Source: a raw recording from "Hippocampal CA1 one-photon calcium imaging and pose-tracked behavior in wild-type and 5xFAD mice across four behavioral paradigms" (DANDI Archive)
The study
The authors imaged dorsal CA1 in freely moving mice in three open-field paradigms and a contextual fear task, to allow study of how cells represent place, movement, objects and context across days, genotypes and treatments.

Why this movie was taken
It is one of many recordings, not chosen for its content. Wild-type male mouse H26 (C57BL/6J, 8 months) explores a 44 x 44 cm arena with four fixed objects, day 2 of 4; no drug is stated. A head-mounted miniscope views CA1 through a GRIN lens; virally expressed GCaMP6s brightens as calcium rises in active neurons. Left: fluorescence, fixed contrast. Right: local dF/F above each pixel's 30th percentile, diffuse background removed, black 0 to white +33.7%; field-wide changes show only on the left. The 59.5 s clip starts 256 s into the session; 7 raw frames are averaged per frame (about 0.35 s), rigidly motion-corrected; pixels 2.53 µm; compression leaves blocky texture. The mouse is not shown. Scored behaviour: object 1 at 7.8-8.4 and 31.2-32.5 s, object 2 at 1.3-1.9 s, object 3 at 21.6-22.1 s; rearing at 40.9-42.5 and 54.2-57.6 s; mean speed 1-13 cm/s.

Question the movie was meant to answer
Which cells change in fluorescence, when and where, and does any change relate to movement, position, rearing or object visits?

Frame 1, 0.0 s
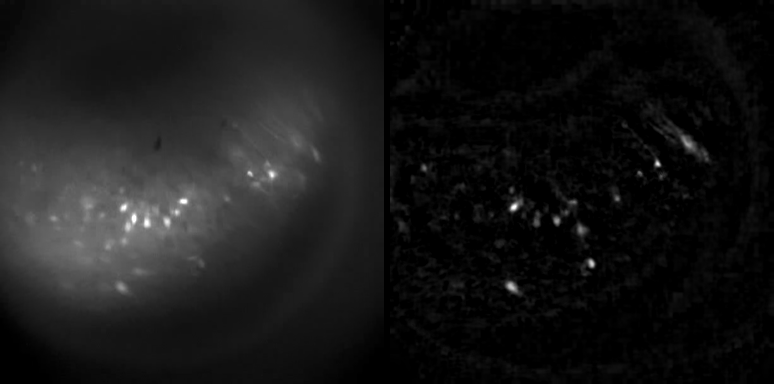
Neurons of dorsal CA1, probably mostly pyramidal cells, are signalling sparsely as the mouse explores. Pyramidal cells combine CA3 input with direct entorhinal input. When a burst of spikes opens voltage-gated calcium channels, the calcium that enters binds GCaMP6s and the soma brightens. The indicator rises over a few hundred milliseconds and in other work decays over a second or more, so each frame reports recent firing rather than single spikes. GCaMP6s here is driven by the general CAG promoter, so interneurons could be labelled too. In other studies, many CA1 cells fire at particular places, some are biased toward objects, and interneurons often follow running speed. This clip can show whether cells brighten around object visits, rearing or movement, but one minute offers few repeats.

Right now about ten compact somata stand above their own baselines, most strongly one in the central cluster and two isolated cells beyond it. Several cells that are bright in raw fluorescence show little dF/F, so their brightness probably reflects high expression, raised resting calcium or sustained activity rather than a fresh transient. Near the lens margin, a bundle of fine parallel processes is also raised, probably dendrites or axons of a neuron seen side-on. The mouse has not yet reached object 2, so these signals precede that visit.

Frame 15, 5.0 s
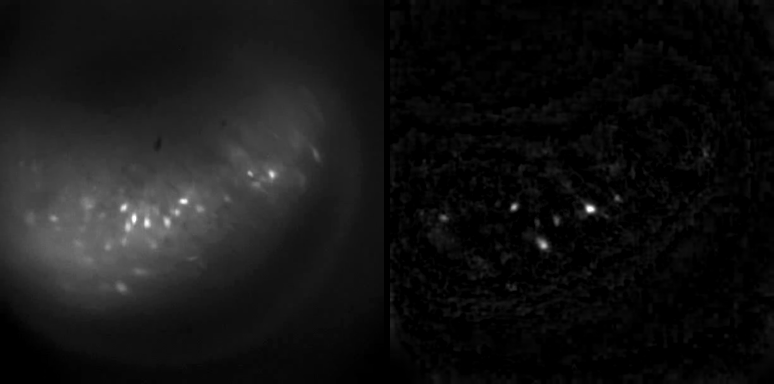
CA1 activity passes from one small group of neurons to another rather than rising everywhere at once. The two isolated cells and the bundle at the lens margin decline in the first few seconds. In the bundle, the fine processes dim before the compact spot at their end, which fits a side-on neuron whose thin dendrites clear calcium faster than its soma.

One central neuron, already active, brightens again around the object 2 visit (1.3-1.9 s), stays high to about 3 s, then decays. A cell below it appears only by 2.5 s and partly re-brightens near 4.3 s, suggesting a second burst. A third, at the far side of the cluster, is bright by 4.3 s with a faint process running parallel to the bundle, probably a dendrite along the shared pyramidal axis.

These staggered onsets could reflect successive place fields as the mouse moves on. An object response is possible for the first cell, but one visit cannot separate object from location. The raw glow also falls by 5 s, but by as much where there are no cells, so it probably reports changing light or optics rather than quieter neuropil.

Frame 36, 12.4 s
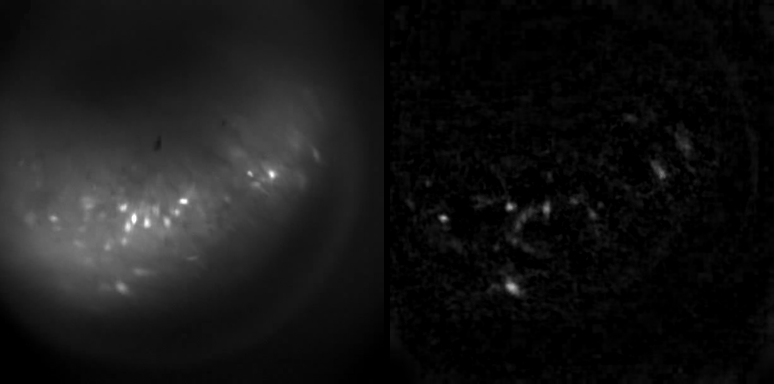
A strong burst in several CA1 neurons precedes the object 1 visit (7.8-8.4 s), and activity then moves to other cells. By 5.7 s the neuron at the far side of the cluster, already raised, fills with calcium along a long straight process, confirming the dendrite suspected earlier. The lens-margin bundle re-brightens on the same axis, and a neuron among the isolated cells fires with them. By 7.4 s the long process has faded while its soma stays bright, again fitting faster clearance in thin dendrites. A neighbouring soma is now bright too. The black zone around the firing cell comes from background removal, not inhibition.

Elongated central cells are brightest at 7.8-8.9 s. One is already rising at 6.7 s, so object contact cannot explain its onset; two others rise only as contact begins. Location or approach is as likely. Raw glow around the cluster also swells at the visit and subsides by 11 s while light elsewhere stays steady, perhaps tracking shared input or defocused cells. Afterwards a lower cell brightens through 12.4 s, while an isolated cell stays raised, suggesting repeated firing.

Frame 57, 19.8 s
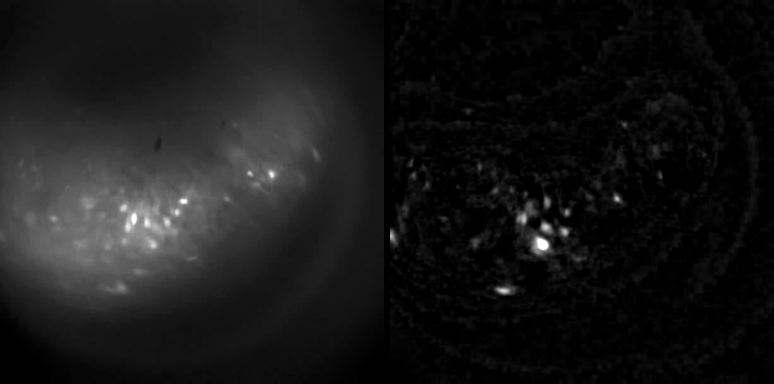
CA1 activity keeps passing between separate neurons, then gathers in the central cluster before object 3 is reached (21.6 s). A cell at the cluster's edge fires by 13.1 s, its soma and one straight process bright at 13.5 s, and has nearly faded by 14.9 s, as expected from a brief burst. Longer episodes follow: an elongated cell toward the lens-margin bundle stays bright from 14.9 to 17.4 s, and another on the opposite side is high from 15.2 to 17.0 s. These probably reflect repeated firing, perhaps while the mouse crosses each cell's place field. A neuron beside the lower cell rises weakly at 15.2-15.9 s, and a soma under a soft arc in the cluster peaks at 16.7-17.4 s.

By 17.7 s a lower neuron fills with calcium, with two process-like streaks above it at 18.4 s. By 19.8 s the streaks are gone but the soma remains. Its offset and orientation suggest a neighbour of the lower cell active at 12.4 s. Several central somata are now bright, one at the display ceiling from 19.5 s, and local raw glow has risen. This cannot be a response to contact with object 3; approach, location or running could explain it.

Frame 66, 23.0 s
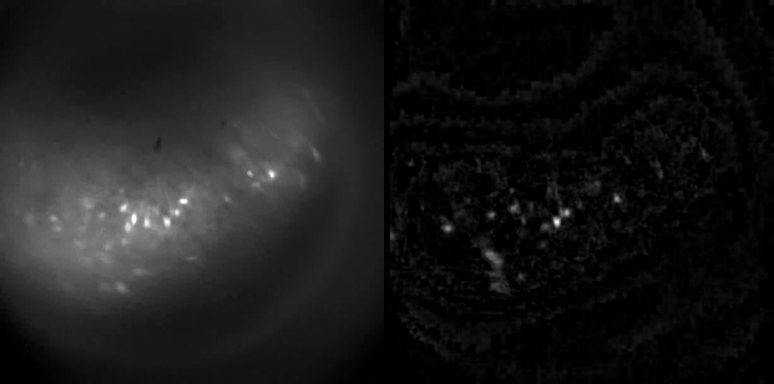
CA1 activity passes from the cells that fired on the approach to object 3 to a different set around and after the visit (21.6-22.1 s). The dominant central neuron leaves the display ceiling after 20.5 s and the lower cell fades steadily from 19.8 s. The central soma is half dim by 22.0 s and nearly gone by 23.0 s, a decay over a couple of seconds that fits calcium clearance and slow GCaMP6s unbinding after a burst.

The soma just above was also active on the approach; it dips by 21.3 s, recovers as contact begins, then falls as its neighbour becomes the brightest central cell at 23.0 s. An isolated neuron on the opposite side, already faint at 20.9-21.3 s, brightens by 22.0 s. These are the best candidates for object 3 cells, but place or leaving fits equally.

Between 22.0 and 22.7 s a broad, soft streak appears above the lower cell's position, probably a dendrite or several overlapping cells out of focus. Local raw glow around the cluster has dropped from its approach peak before contact, and the wider field stays bright through 23.0 s, so glow does not mark the end of this visit.

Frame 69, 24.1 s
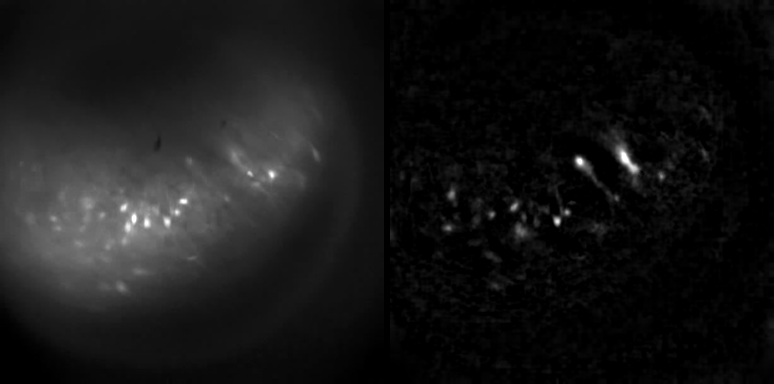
Two CA1 neurons fire strongly and almost together, about two seconds after the mouse leaves object 3. Both are near baseline at 23.7 s, apart from a faint patch where one will brighten, and both are intense by 24.1 s, also in raw fluorescence. One has a compact bright body and a thin process; the other is elongated along nearly the same axis, with a diffuse halo. Calcium filling the process this fast fits a burst of spikes invading the dendrite. The spot near the process's end was already raised at 23.0 s, so it is probably another soma that the process crosses.

Shared input, or overlapping place fields, could explain the near-synchrony; no scored contact or rear coincides, so object contact is unlikely as the direct trigger.

Meanwhile the bright central neuron stays raised with a fine process above it, suggesting continued firing, while the broad lower streak fades over about a second.

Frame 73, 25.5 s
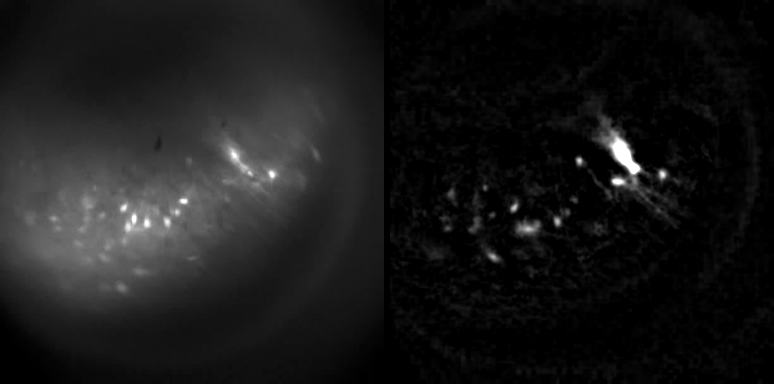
The elongated CA1 neuron turns its burst into sustained activity, while its near-synchronous partner falls quiet. The elongated cell is intense at 24.4 s and stays so through 25.5 s, also brightening in raw fluorescence, so it is probably still firing. Calcium also fills fine processes running from one end toward the lens margin by 24.8 s, with a softer fan at the other end. This fits apical and basal dendrites invaded by spikes, though overlapping cells could contribute. The fine processes are already dimming by 25.5 s while the soma holds.

The partner's soma and process decline after 24.4 s, so shared input may have started both cells but did not keep both firing. The spot at the process's end fades early too, which weakens its reading as a separate soma.

A neighbouring soma joins by 24.8 s, and a lower central cell brightens with a faint process. A small soma beyond the elongated cell rises by 25.5 s. No scored contact or rear occurs, so place or movement remains more likely.

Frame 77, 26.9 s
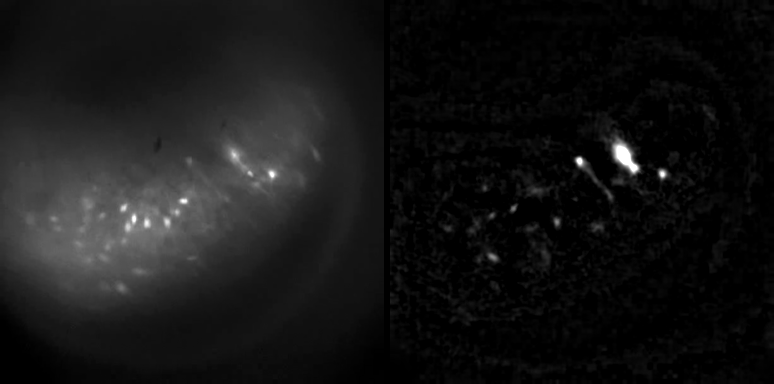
The partner neuron fires again about two and a half seconds after its first burst, while the elongated CA1 cell begins to wind down. The partner's soma and process fade to a low level by 26.2 s, then both brighten by 26.6 s and strengthen through 26.9 s, so spikes probably invade the same dendrite again. The spot at the process's end returns with it, further favouring a part of this neuron over a separate soma. The earlier note that the partner falls quiet therefore described only a pause.

The elongated cell does not re-brighten with it, so the two share an onset but not this second burst. Its fine processes are nearly gone by 26.6 s and its halo shrinks; the soma is still at the dF/F display ceiling, but its raw fluorescence is already falling. The neighbouring soma and central cells fade, and the small soma beyond stays raised. Raw glow peaks at 25.9 s and falls by 26.9 s most strongly beyond the cells, so light or optics, not neuropil, probably causes it. No scored contact or rear coincides.

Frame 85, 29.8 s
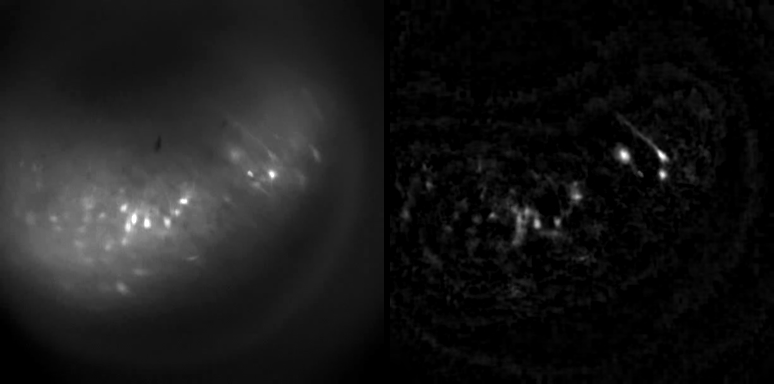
The elongated CA1 neuron stops sustaining its burst and decays, while new neurons fire before the second object 1 visit (31.2-32.5 s). Its halo is gone by 28.0 s and its soma shrinks and dims steadily through 29.8 s, as expected when spiking slows and calcium is cleared. Its partner's second burst ends sooner, near baseline by 28.0 s, while the small soma beyond stays raised.

A neuron at the central cluster's edge appears by 28.0 s. A process-like streak is clear at 28.3 s but gone by 29.4 s, with the soma still bright, again fitting faster clearance in thin dendrites. By 29.4 s another neuron beside the small soma brightens along a long straight process, stronger at 29.8 s and visible in raw fluorescence, so spikes probably invade its dendrite.

Central somata and raw neuropil glow also rise by 29.8 s, as they did around the first object 1 visit. Contact has not begun, so approach, place or running is likelier.

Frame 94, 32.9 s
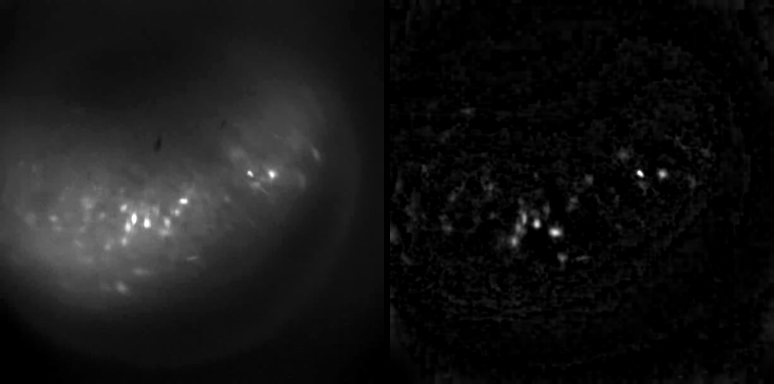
A central CA1 neuron fires a strong burst before the mouse touches object 1, and neighbouring cells rise as contact begins. Its soma reaches the display ceiling by 30.1 s, also in raw fluorescence, with faint processes on opposite sides at 30.5 s that probably carry dendritic calcium. These fade by 31.9 s while the soma holds, then shrinks through 32.9 s. Because the burst precedes contact (31.2-32.5 s), approach or place explains its onset better than touch.

The elongated central somata brighten at 31.2-31.9 s and partly subside by 32.9 s. The same cells were active around the first object 1 visit, which suggests a link to that object or its location. The link is not specific: one of them also rose near 20 s, before object 3, another near 16 s with no visit, and shared glow may contribute.

Elsewhere, the straight-process neuron loses its process and then its soma signal by 31.9 s, and the earlier sustained cell keeps decaying. Between them and the still-raised small soma, another small cell strengthens during contact and outlasts it.

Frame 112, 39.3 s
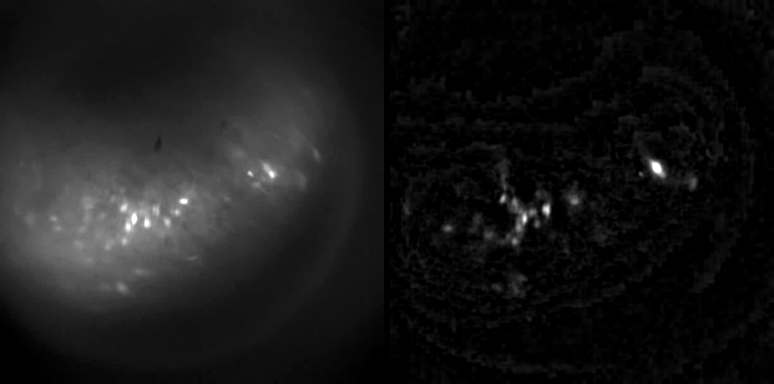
CA1 settles after the object 1 visit, then two neurons fire in turn with no scored contact or rear. The central neuron that burst before contact is almost back to baseline by 35.1 s, though the elongated central somata stay modestly raised.

Between 35.1 and 35.4 s a neuron between the central cluster and the isolated cells fills its round soma and a curved, apparently branching process. It stays bright to about 36.5 s and is mostly dim by 37.2 s, suggesting a short burst that invaded the dendrite. By 36.8 s an elongated neuron among the isolated cells is intense, also in raw fluorescence, with a streak and faint fan at one end. It remains saturated through 38.3 s and shrinks by 39.3 s, so its firing probably lasted longer. The small cell beside it seems to drop in dF/F but persists in raw fluorescence, so background removal may exaggerate its loss.

By 39.3 s several central cells and the raw glow around them rise together while the mouse moves fast (11 cm/s averaged over 38-40 s). This precedes the rear (40.9 s), so movement, location or rear preparation could explain it.

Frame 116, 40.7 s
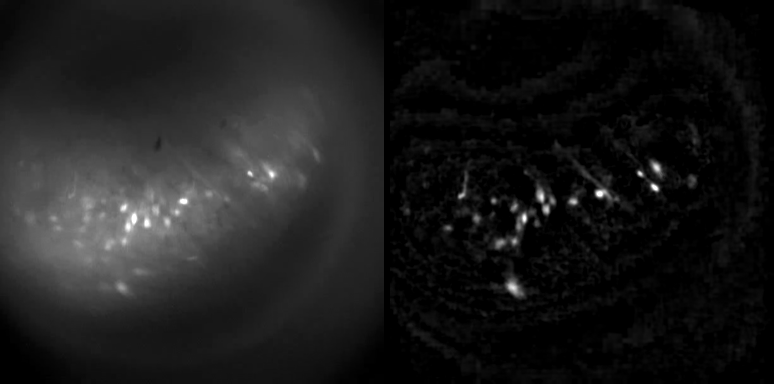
Many CA1 neurons now fire almost together across the field, the broadest co-activation so far, just before the mouse is scored as rearing (40.9 s). The lower cell begins to rise by 39.7 s. At 40.0-40.4 s it is joined by a neuron with a straight process at the far side of the cluster, several central cells, two somata between the cluster and the isolated cells, and two compact spots along one fine process among the isolated cells. Calcium fills long, roughly parallel processes, so spikes probably invade apical dendrites in several neurons. By 40.7 s the far-side and central processes are dimming while the somata largely hold.

The elongated isolated cell keeps decaying, so the rise is selective. Constantly bright cells keep their raw contrast, so a focus shift is unlikely to create the synchrony. Shared input is a likely cause: the mouse has just run to the wall (reached at 39.6 s), so place, slowing or rear preparation could provide it. A sharp-wave ripple is possible, but in other work synchronous CA1 ensembles also form during exploration without ripples (PMC12517686). Onset precedes the scored rear, so the upright posture itself is not the trigger.

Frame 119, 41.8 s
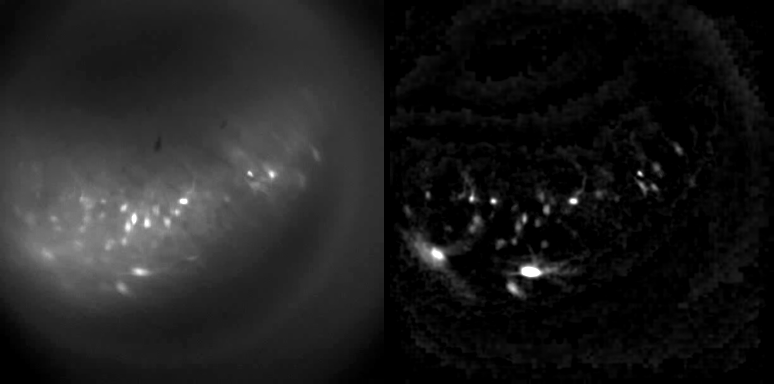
CA1 adds a new set of neurons once the rear is under way (40.9-42.5 s), as the earlier co-active group winds down. The long process, the bright neuron near it, the upper central somata and the isolated cells fade in turn by 41.8 s, though many are still above baseline. Meanwhile the soma between the central cluster and the isolated cells stays bright and fills a curved process by 41.1 s. It lies about 30 µm from the round soma that fired at 35.4 s, so it is a different neuron. Its process looks branched only where it meets the fading dendrite of a neighbour.

A round soma beside the cluster peaks at 41.1 s, and its neighbour at 41.5 s; a forked process there comes from that neighbour and the adjacent far-side neuron. A neuron near the lens edge goes from a faint patch to intense over the same step, with a wide halo suggesting defocused dendrites. Last, a neuron near the lower cell saturates by 41.8 s, with processes radiating from both ends across the shared pyramidal axis and one rising toward the cluster. That shape could suggest a horizontal interneuron, but the movie cannot identify it.

These late onsets fit rearing better than the earlier burst did, though place or shared input remains possible.

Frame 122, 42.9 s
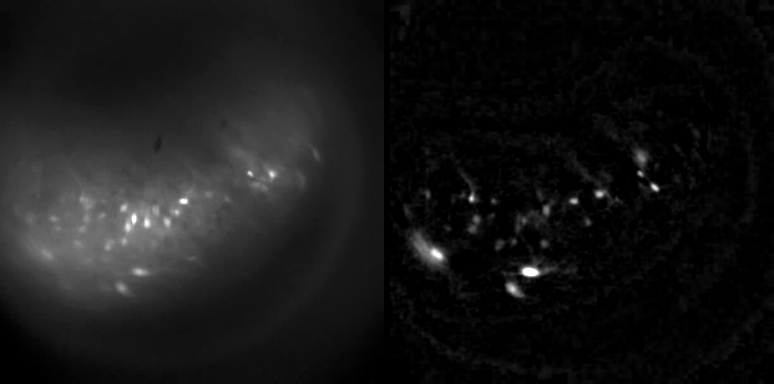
As the rear ends (42.5 s), part of the group that fired just before it fires again, while most neurons that joined during the rear clear calcium. The neuron with radiating processes loses most of its dendritic signal by 42.9 s, though its soma remains saturated. The soma between the central cluster and the isolated cells dims after its curved process fades, and the round soma beside the cluster declines steadily. The lens-edge neuron decays least: its soma and the halo on one side persist, so it may still be firing.

The fork comes apart into its two neurons. The far-side neuron's straight process is gone by 42.5 s, while the neighbour keeps its soma bright and its own curved process strengthens through 42.9 s, suggesting continued firing or a second burst.

At 42.9 s a soma nearer the isolated cells and a spot among them brighten abruptly; both fired at 40.0-40.7 s. A diffuse patch beside them also rises. Dropping to all fours, moving on or a shared place or input could drive them again. Raw glow falls together, most strongly beyond the cells, so light or optics is a likelier cause than neuropil.

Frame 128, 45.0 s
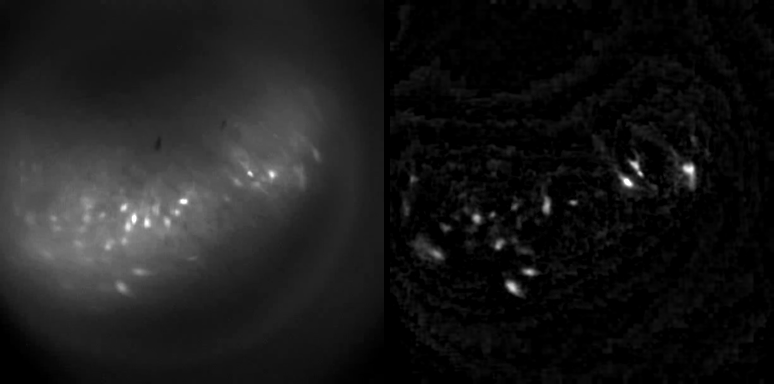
After the rear, CA1 firing moves to neurons among the isolated cells, which come on one after another while the rear-linked cells clear calcium. The soma nearer this group peaks around 43.2 s with a faint process, then fades. Within the group, a diffuse patch gives way by 43.9 s to an intense soma with fine, diverging processes, probably a spike burst invading the dendrites. These processes dim first. By 44.6 s an elongated neighbour, near baseline a frame earlier, is intense, and a broader body toward the lens margin brightens and strengthens through 45.0 s. With no scored contact or rear, place or movement could explain this sequence.

Across the field, the far-side neuron fires again, its soma and straight process bright at 43.2-43.9 s beside the fading neighbour that completed the fork. It too fired just before the rear, so at least three neurons of that group fire twice, about three seconds apart and together each time. That repeat favours shared input or overlapping place fields over chance. The neuron with radiating processes decays steadily, while the cell beside it holds its signal. The lens-edge neuron now declines too, so any continued firing there was brief.

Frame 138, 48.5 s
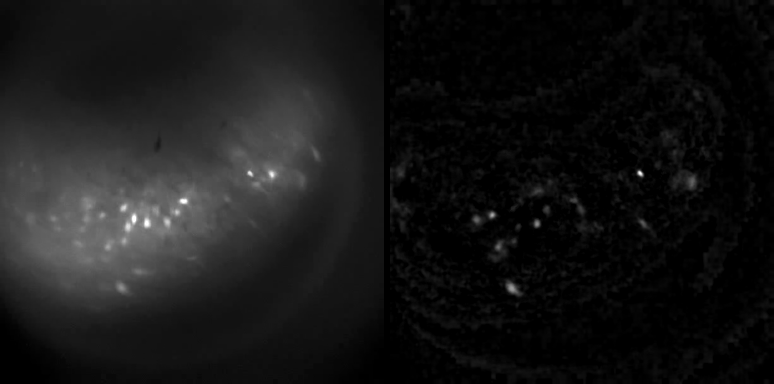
CA1 enters a quieter phase: the neurons that fired after the rear clear calcium, and only modest activity replaces them. Among the isolated cells, the diverging processes fade first, then the elongated soma is nearly gone by 46.8 s. The broader body toward the lens margin dims to a diffuse patch. One compact soma, which matches a bright raw cell, stays raised through 48.5 s, suggesting continued firing. It was part of the signal read earlier as one neuron with diverging processes, so that signal probably included two overlapping cells.

The neuron with radiating processes reaches baseline by about 46.8 s, while its neighbour declines only slowly. The lens-edge neuron also fades.

Lower central cells brighten at 46.1-46.8 s with soft, spreading signal, perhaps defocused dendrites or local neuropil, then subside by 48.5 s. On the far side of the cluster, below the two neurons of the fork, a small soma climbs slowly to a peak near 47.8 s and outlasts them. With no scored contact or rear, place or changing speed could explain this weak turnover.

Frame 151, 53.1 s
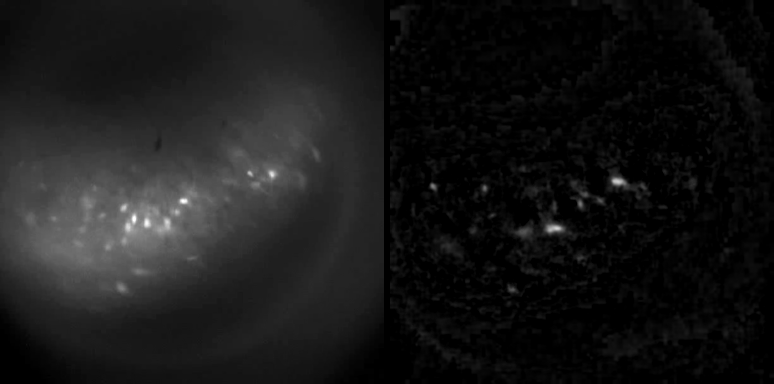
CA1 leaves its quiet phase as neurons fire in overlapping turns, before the second rear (54.2 s). A soma between the central cluster and the isolated cells, next to but distinct from the curved-process neuron of the rear, fires briefly at 49.2 s. By 50.0 s the signal at the compact soma among the isolated cells strengthens sharply, together with an elongated neighbour, and calcium fills processes at both ends of the pair. The bright area is several times larger than the compact soma and centred about 7 µm away, so a larger overlapping neuron probably fires there. Its signal drops by 51.0 s while the neighbour holds, then fades through 52.4 s, so the two probably share an onset but not burst duration.

The soma position active at 49.2 s brightens again at 50.7-52.4 s beside another soma, now with a process. On the far side of the field another soma is raised at 51.4-52.8 s. Meanwhile a central cell is modestly raised beneath a diffuse fan at 51.0 s, and its soma becomes intense only by 52.4 s. The fan could be its dendrites receiving strong input first, or overlapping neurons. By 53.1 s the fan fades and the soma holds, while a soma near the isolated cells newly brightens.

No scored contact or rear occurs, so place or movement could explain this sequence. No broad co-activation like that before the first rear has appeared yet.

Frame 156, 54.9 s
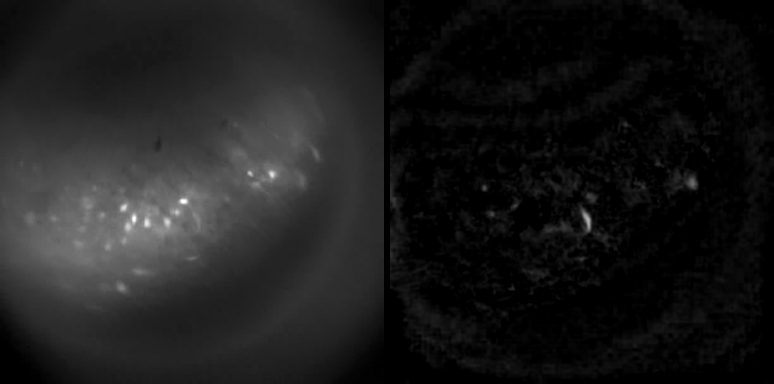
CA1 enters the second rear (from 54.2 s) in a quiet state, and one neuron's process then lights up while earlier cells clear calcium. The soma near the isolated cells is mostly dim by 53.9 s. The central soma declines more gradually and is nearly gone by 54.9 s, as expected once bursting stops.

A neuron toward the lens margin, already raised at 49.6-51.4 s and dim at 53.1 s, rises again by 54.2 s and stays raised through 54.9 s. Beside the central cluster, a curved process is faint at 54.6 s and strong by 54.9 s, also in raw fluorescence. It is probably a dendrite invaded by spikes, but no clear soma brightens with it. A defocused soma could contribute: constantly bright cells have lost about a tenth of their raw contrast, so focus is starting to shift.

The curved process follows rear onset, so posture could drive it, although place remains possible. The mouse is almost still (about 2 cm/s) and, unlike in the first rear, away from the wall. No broad co-activation precedes this rear, which weakens rear preparation as a general explanation for the burst before the first one.

